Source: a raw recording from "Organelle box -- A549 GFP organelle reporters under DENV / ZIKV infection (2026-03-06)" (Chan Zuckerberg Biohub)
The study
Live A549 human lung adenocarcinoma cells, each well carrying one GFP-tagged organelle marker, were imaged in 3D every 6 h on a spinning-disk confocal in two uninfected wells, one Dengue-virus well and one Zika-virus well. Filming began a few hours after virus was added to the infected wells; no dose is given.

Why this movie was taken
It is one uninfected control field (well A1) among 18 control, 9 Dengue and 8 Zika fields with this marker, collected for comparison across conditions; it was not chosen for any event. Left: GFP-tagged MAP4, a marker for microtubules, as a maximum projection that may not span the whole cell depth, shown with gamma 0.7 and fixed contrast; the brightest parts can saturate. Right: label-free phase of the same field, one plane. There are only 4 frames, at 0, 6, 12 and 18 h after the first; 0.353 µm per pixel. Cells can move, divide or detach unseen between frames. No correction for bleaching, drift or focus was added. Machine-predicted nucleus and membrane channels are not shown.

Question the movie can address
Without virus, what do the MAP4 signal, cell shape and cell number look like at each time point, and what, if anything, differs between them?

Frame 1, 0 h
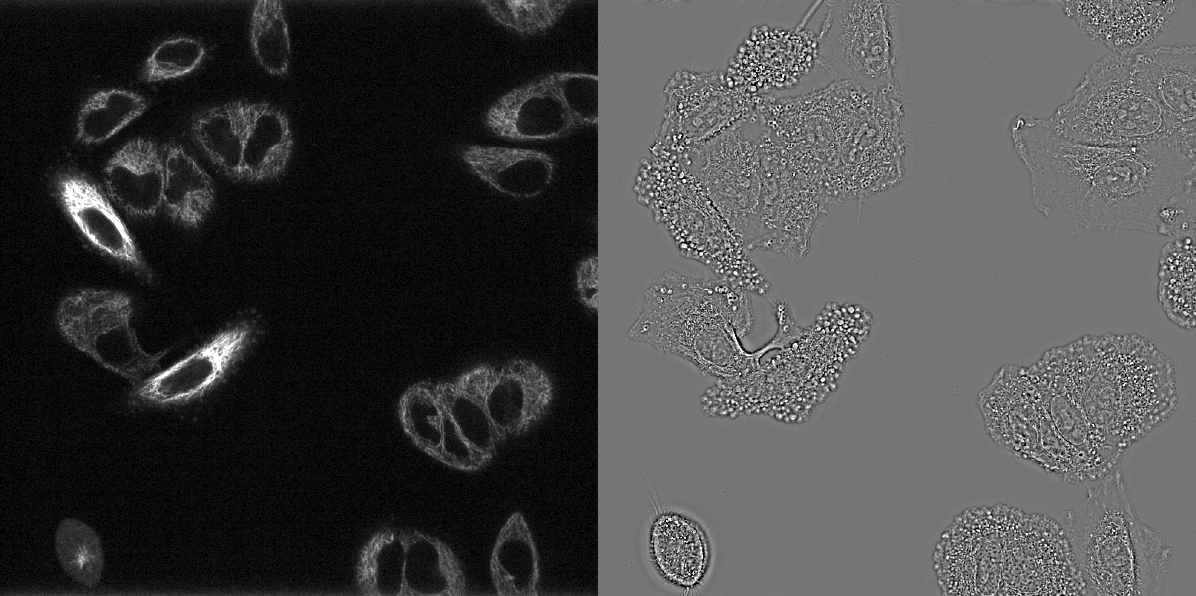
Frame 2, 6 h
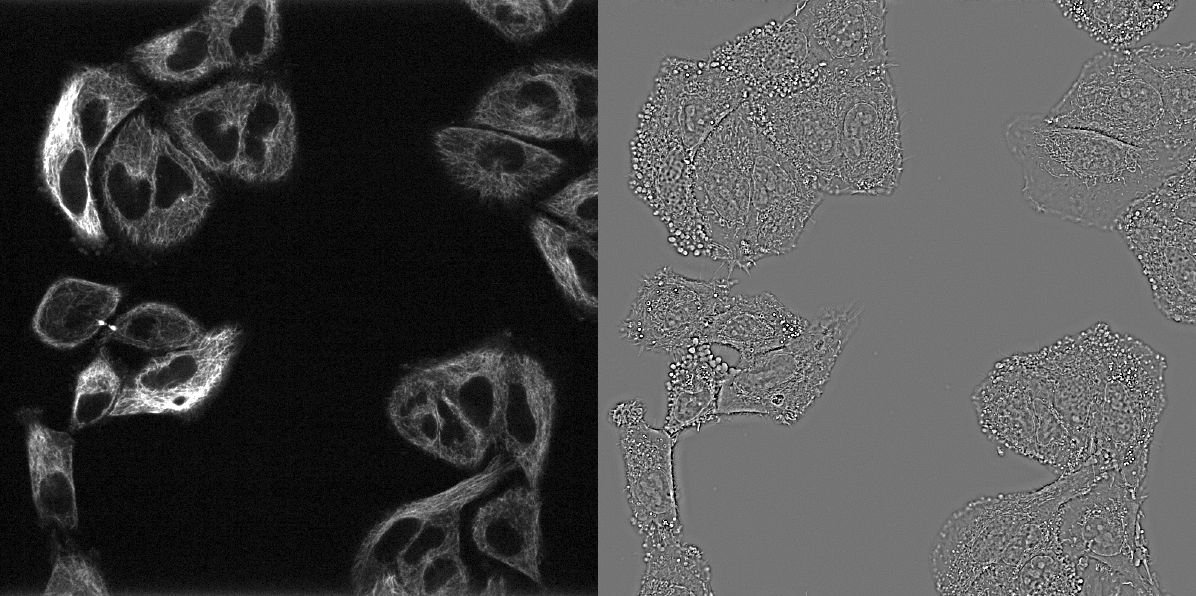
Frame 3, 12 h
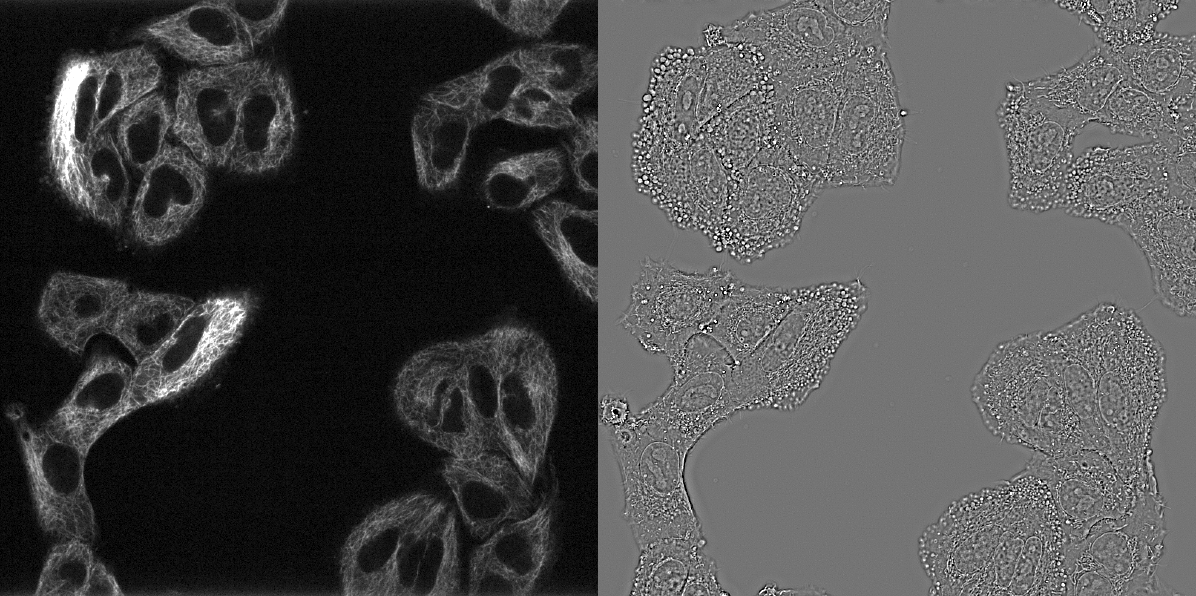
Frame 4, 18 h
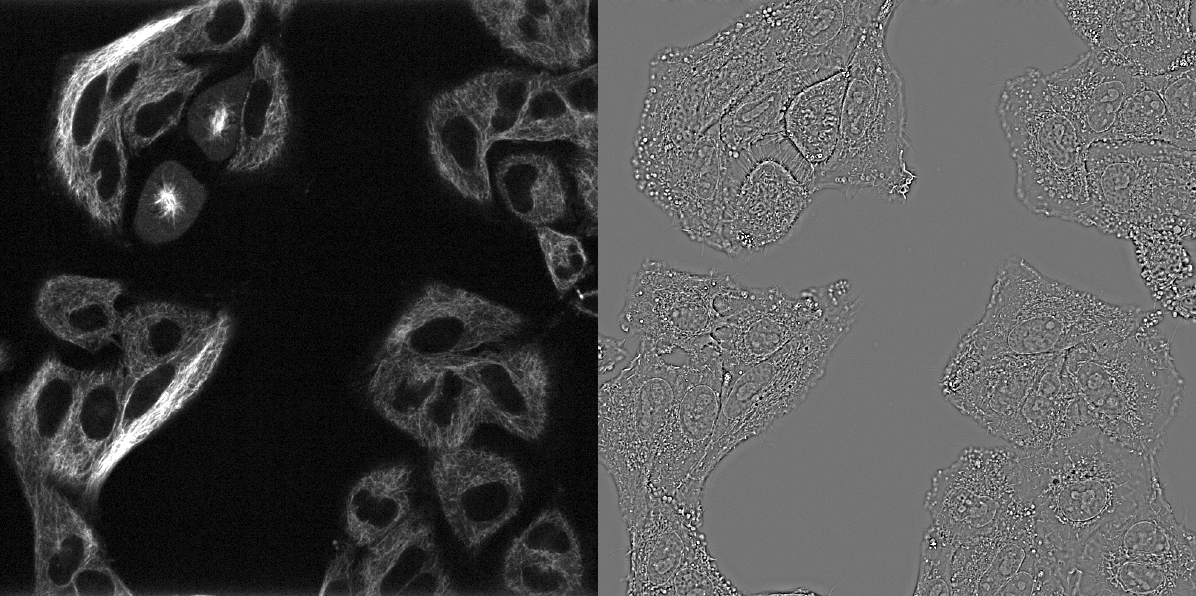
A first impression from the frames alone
Every pre-division mitotic cell caught has one radial MAP4 focus and none has a clear two-poled spindle. All three early mitotic cells show a single star or focus in a hazy cell body. No fusiform bipolar spindle appears in any frame. In cycling cells metaphase is usually well represented, so three single-focus figures could mean long prometaphase, transient monopolarity from excess tagged MAP4, or spindles seen end-on. The midbody at 6 h shows that at least one cell in the field did complete division. With only three cells, chance remains a good explanation, and the 0 h cell is a less certain mitosis.

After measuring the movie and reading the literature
Only one of three dividing cells shows one star
Of three dividing cells said to show one microtubule star each, only one does; the others are elongated or two-lobed, and although none shows a textbook spindle, early division stages, a possibly shallow image and tiny numbers are enough to explain that.

When a human cell enters mitosis its microtubules gather into a spindle, first around close poles, then as a two-poled fusiform body (established knowledge). The first reader saw three mitotic cells in an uninfected GFP-MAP4 field, each with one star, and wondered about long prometaphase, monopolarity from the tag, or viewing angle.

The tests that would decide this, a second pole in the z-stack, DNA or centrosome labels, an untagged control and fast filming, cannot be run on these movies. What can be measured changes the observation. Only 1 of 3 cells, at 0 h, has one compact focus at every smoothing scale. The upper cell at 18 h is 10.6 um long, aspect ratio 2.0, with fibres along its length, though separate poles are not resolved. The lower one has two maxima 3.3-4.5 um apart at 4 of 5 scales, with saturation a caveat. A textbook fusiform spindle is indeed absent, 0 of 3.

Three of five other movies gave five more such cells by eye, again with 0 of 5 clean spindles. Two show only dim specks, and one a one-sided MAP4 fan. By eye that fan lies on one half of a plate-like band in phase, which would suit a tilted spindle cut by a shallow slab. An automatic score did not support the plate: 38% of 192 random positions scored as high, and no mitotic cell stood out. The fan also overlaps half the band. So this support is visual only.

Could the projection have produced the finding? Yes: the record warns that it may not span the cell, and interphase nuclei stay dark, though those holes were chosen for darkness. For the three main cells, no cut-off pole is directly shown. Gamma and saturation can also merge maxima at 18 h, but not at 0 h.

Some divisions complete: midbodies or daughter pairs are visible in all six movies. That argues against a lasting block, not a short delay.

I commit to ordinary early mitoses, by stage, tilt and depth together, about 85%; projection loss as main cause about 45%, stage sampling about 35%. A MAP4-tag delay or true misorientation remains possible at about 6% and 5%. The nearest opened paper, PMC4490568, describes poles that separate after nuclear envelope breakdown and uses 4 um in 3D as its bipolar limit, in MDCK II cells. Nothing here is shown to be new; the archive's z-stacks would be the next step.

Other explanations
1. Stage sampling alone (prometaphase, poles not yet apart), full depth captured: about 35%, included in the 85%. For: 8 cells, close maxima, no proven plate. Against: two cells with almost no visible spindle.
2. Delay or transient monopolarity from tagged MAP4: about 6%. For: 0 of 8 clean bipolar figures. Against: 2 of 3 main figures not single foci; divisions complete. Untested: no untagged control, no timing.
3. Real misorientation of spindles (adhesion, or MAP4 excess): about 5%. Would look like projection loss; tilt cannot be measured.
4. Not pre-anaphase mitosis in some cells (rounded or dying), about 4%: the 0 h cell and the dim cells are the least certain.
5. Saturation merging poles: contributes to the two 18 h cells, cannot explain the unsaturated 0 h cell.

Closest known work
Nearest opened: PMC4490568 (passages). Same: centrosomes may finish separating only after nuclear envelope breakdown, so close poles are normal early in mitosis; monopolar/bipolar is scored with at least 4 um as bipolar. Differs: MDCK II cells, centrosome labels, 3D. Nothing biological is left as new: only an unexplained 0 of 8 clean spindles in GFP-MAP4 A549 cells.
PMC2719800 (opened, passages): colorectal cancer prometaphases are often multipolar and become bipolar; whole-cell projections of fixed cells. Differs: multipolar, not single-focus.
PMC12193269 (opened, passages): spindle orientation in xy and z; z defects without FAK. Differs: no MAP4 reporter or A549.
PMC10232483 (opened, passages): EGFP-MAP4 in SH-SY5Y protrusions; no spindle data in the passages read.
PMC8394630 (abstract only): ATAT1 depletion gives true monopolar arrest; contrast.
Searches on MAP4 and spindles returned nothing on GFP-MAP4 A549 mitosis.

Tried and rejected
Automatic phase plate score with 192 random positions as null: found no plate in any of 8 mitotic cells, including the one seen by eye; not a validated detector. Counting maxima as poles: depends on smoothing in the upper 18 h cell. Aspect ratio as a monopolar/bipolar test: rejected, a one-sided fan also gives 1.46 and the 0 h focus 1.51. Upper 18 h cell as anaphase seen from its flanking textured patches: disfavoured, as fibres run parallel to the gap rather than across it, not excluded. Claim that all three main cells are projection-cut: withdrawn. Tracing the 0 h cell to daughters at 6 h: cells lie nearby, but the gap and field edge prevent it. Mitotic cells were found by eye, so out-of-slab cells may have been missed.

